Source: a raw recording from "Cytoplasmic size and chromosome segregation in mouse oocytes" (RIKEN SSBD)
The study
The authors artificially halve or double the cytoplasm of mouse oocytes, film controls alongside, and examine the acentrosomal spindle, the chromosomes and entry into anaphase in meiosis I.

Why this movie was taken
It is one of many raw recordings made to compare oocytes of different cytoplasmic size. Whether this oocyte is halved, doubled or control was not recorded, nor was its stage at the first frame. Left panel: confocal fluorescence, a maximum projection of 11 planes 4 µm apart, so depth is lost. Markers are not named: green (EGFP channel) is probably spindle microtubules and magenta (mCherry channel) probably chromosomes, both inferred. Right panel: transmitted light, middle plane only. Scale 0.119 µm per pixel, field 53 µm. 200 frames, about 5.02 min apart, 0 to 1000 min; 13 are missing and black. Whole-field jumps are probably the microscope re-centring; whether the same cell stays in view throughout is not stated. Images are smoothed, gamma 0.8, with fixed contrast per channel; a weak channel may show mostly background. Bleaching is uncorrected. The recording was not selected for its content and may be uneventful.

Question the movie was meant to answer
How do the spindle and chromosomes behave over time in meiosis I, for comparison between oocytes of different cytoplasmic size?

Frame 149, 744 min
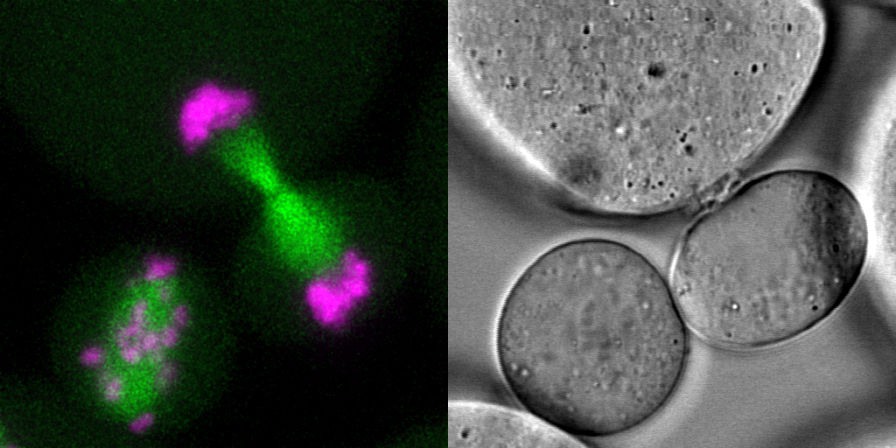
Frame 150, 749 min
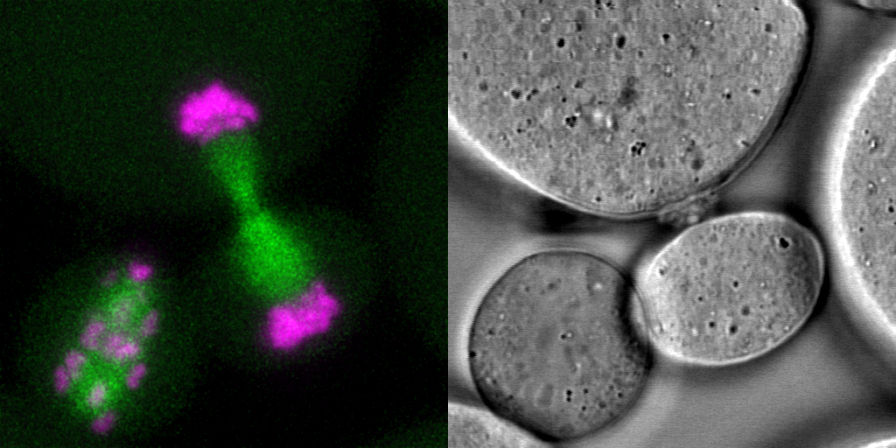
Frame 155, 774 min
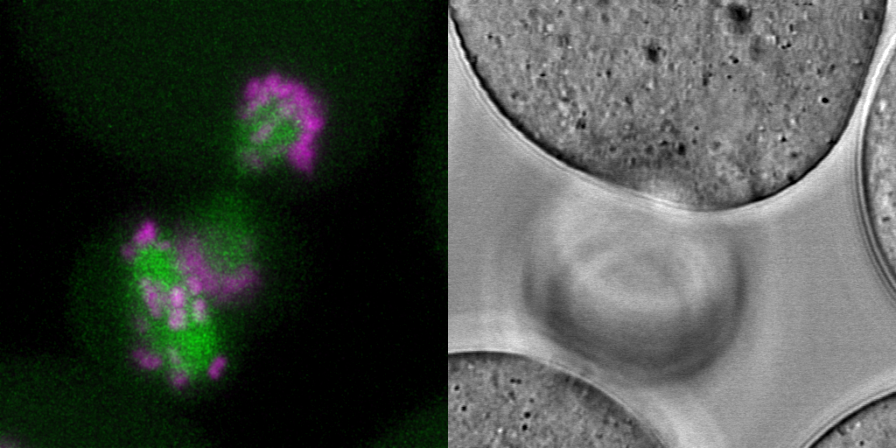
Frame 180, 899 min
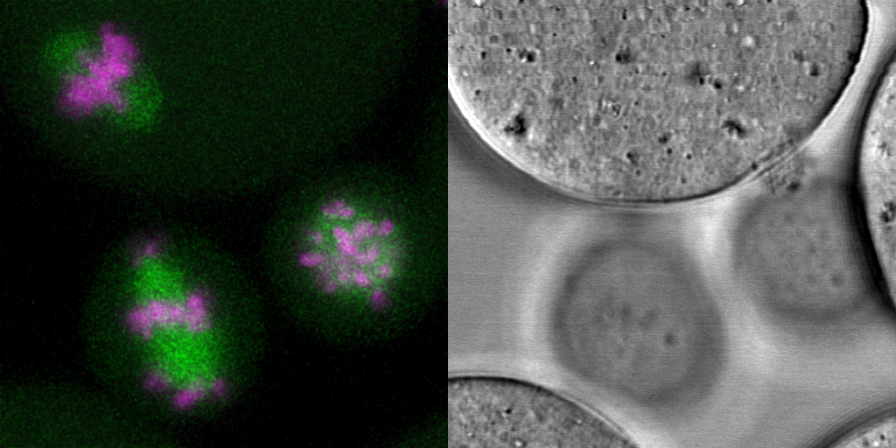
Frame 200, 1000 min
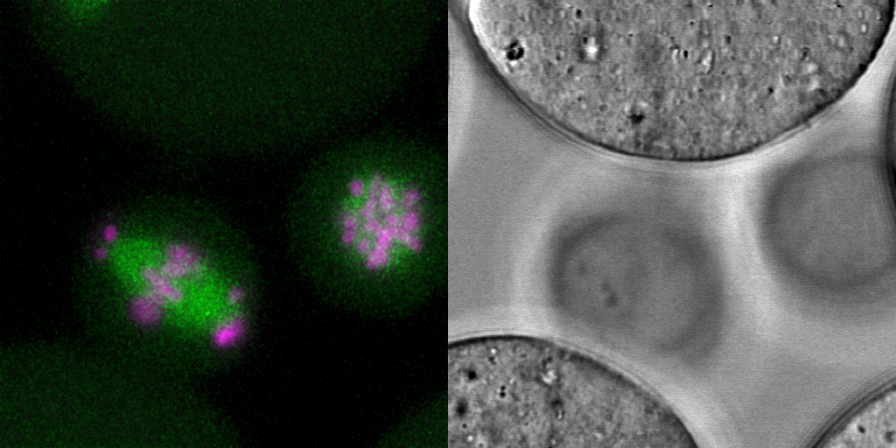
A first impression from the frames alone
Chromosomes stay at both spindle poles for over three hours while a central band forms between them. Seen: from about 809 to 1000 min several chromosomes lie at or beyond both ends of a bipolar microtubule mass, often one or two at one end and two or three at the other, while others sharpen into a central band. The pattern survives several rotations, so it is not one chance projection. Established: mono-oriented chromosomes collect near poles when attachment is not corrected or when arm-directed pushing is weak. Inference: polar body cytoplasm may support bipolarity but not complete congression, or the set may contain prematurely separated chromatids that cannot biorient. An abortive partial anaphase is less likely because the central band persists.

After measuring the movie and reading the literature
Chromosomes stranded at polar-body spindle ends for hours
In one small discarded sister cell (polar body) of a mouse egg, most chromosomes gathered in a middle band while others stayed near both ends of the spindle for over three hours; one cluster moved from an end into the band.

The missing tests come first: no kinetochore marker, no stable-microtubule assay and no z-stack are available, so why chromosomes stay at the ends is untested. What follows is one polar body in one movie.

The small cell is taken to be a first polar body from its size and its place beside dividing oocytes; its parent is uncertain. At about 714-770 min its chromosomes are scattered along an already bipolar spindle. From 809 min until the film ends at 1000 min, most form a central band and the rest lie in groups near both ends.

I straightened the spindle in all 38 decoded frames and summed chromosome signal along it. Three groups stay apart. Late on they hold about 12%, 59% and 30% of the signal, with the end groups mostly 4-10 um from the band. The maximum projection inflates the end shares by flattening the crowded band. It could not have created end groups by projecting a plate rim, since the band is edge-on and the spindle turned through roughly 70 degrees. Depth off the axis remains unknown.

The groups are not frozen. In frames 170-174 a cluster leaves one end and reaches the band; the band share goes from 50% to 59%, with the same direction for three band widths. Part of the drop at that end preceded the visible event, so the shares alone do not time it. At the other end a chromosome twice approached the band and went back. These movements fit slow, incomplete congression with a few chromosomes not bioriented, and fit poorly with an abortive anaphase. Single chromatids, or decline of the polar body, remain possible.

One simple score failed: the share of signal in the best 5-um band is 0.66 here, 0.88 in the neighbouring oocyte's meiosis II spindle, but also 0.66 in the scattered polar body of L30. The band therefore rests on the straightened images and kymograph, not on that number.

None of three other movies repeats the exact pattern. L30's polar body shows lasting outliers without a clear band; in L45 and L10 the polar body leaves view too early to tell.

The nearest paper opened, PMC6680117, shows in mouse oocytes that prometaphase II chromosomes move towards the poles, that syntelic ones lie near them, and that congression takes about 70 min. What is left as new is a single polar body holding such a state for hours. The source was read only as an abstract, which does not mention it, and ten searches found no description. The observation is sound, the likely explanation ordinary.

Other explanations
(1) Single chromatids from premature separation, about 0.15. For: some end blobs are small (about 0.02-0.05 of signal, others about 0.09-0.11). Against: the two small top lobes stay about 2 um apart and move together, as one two-armed chromosome could. Not decidable: planes are 4 um apart.
(2) Decline of a dying polar body as the sole cause, about 0.15. For: polar bodies degenerate (PMC6680117 calls the first one deteriorating), and L30's scattered polar body fits. Against: spindle, cell and most of the signal persist to 1000 min. It may also be the cause behind the main explanation.
(3) Abortive partial anaphase, about 0.05. Against: end chromosomes came before the sharp band, visible net movement was into the band, spindle length nearly constant.
(4) Projection or plate-edge artefact, about 0.05. Against: spindle angle ranged 15 to 83 degrees with the pattern kept, and the band is seen edge-on. Depth is lost, so end chromosomes could be off the spindle's side in z, though not at the equator.

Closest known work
PMC6680117, opened in passages: live 3D tracking in mouse meiosis II oocytes. Same: chromosomes move towards the poles in prometaphase II, and pole-near ones are syntelic. Differs: it follows the oocyte, where congression is complete in 70 +/- 20 min; the first polar body is only called deteriorating. Left as new: the long-lasting band-plus-poles state inside one polar body.
PMC7253481, opened in passages: spindle bipolarisation in mouse oocytes; no polar-body spindle behaviour in the passages returned.
PMC4282051, not opened (abstract): congression from pole to equator in mitosis via CENP-E and CENP-Q. Same kind of movement, other cells.
PMC3179692, not opened (abstract): chromosome-induced polar body extrusion; does not describe this.

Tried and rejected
Chromosome counting and blob brightness as a test for single chromatids: overlap and 4-um planes make both unreliable. Best 5-um band share as a plate detector: rejected, it gave 0.66 for both this cell and the scattered L30 polar body. The second polar body in the field as a strict control: often end-on. Single identity across frames 154-159 and the parent oocyte: ambiguous.

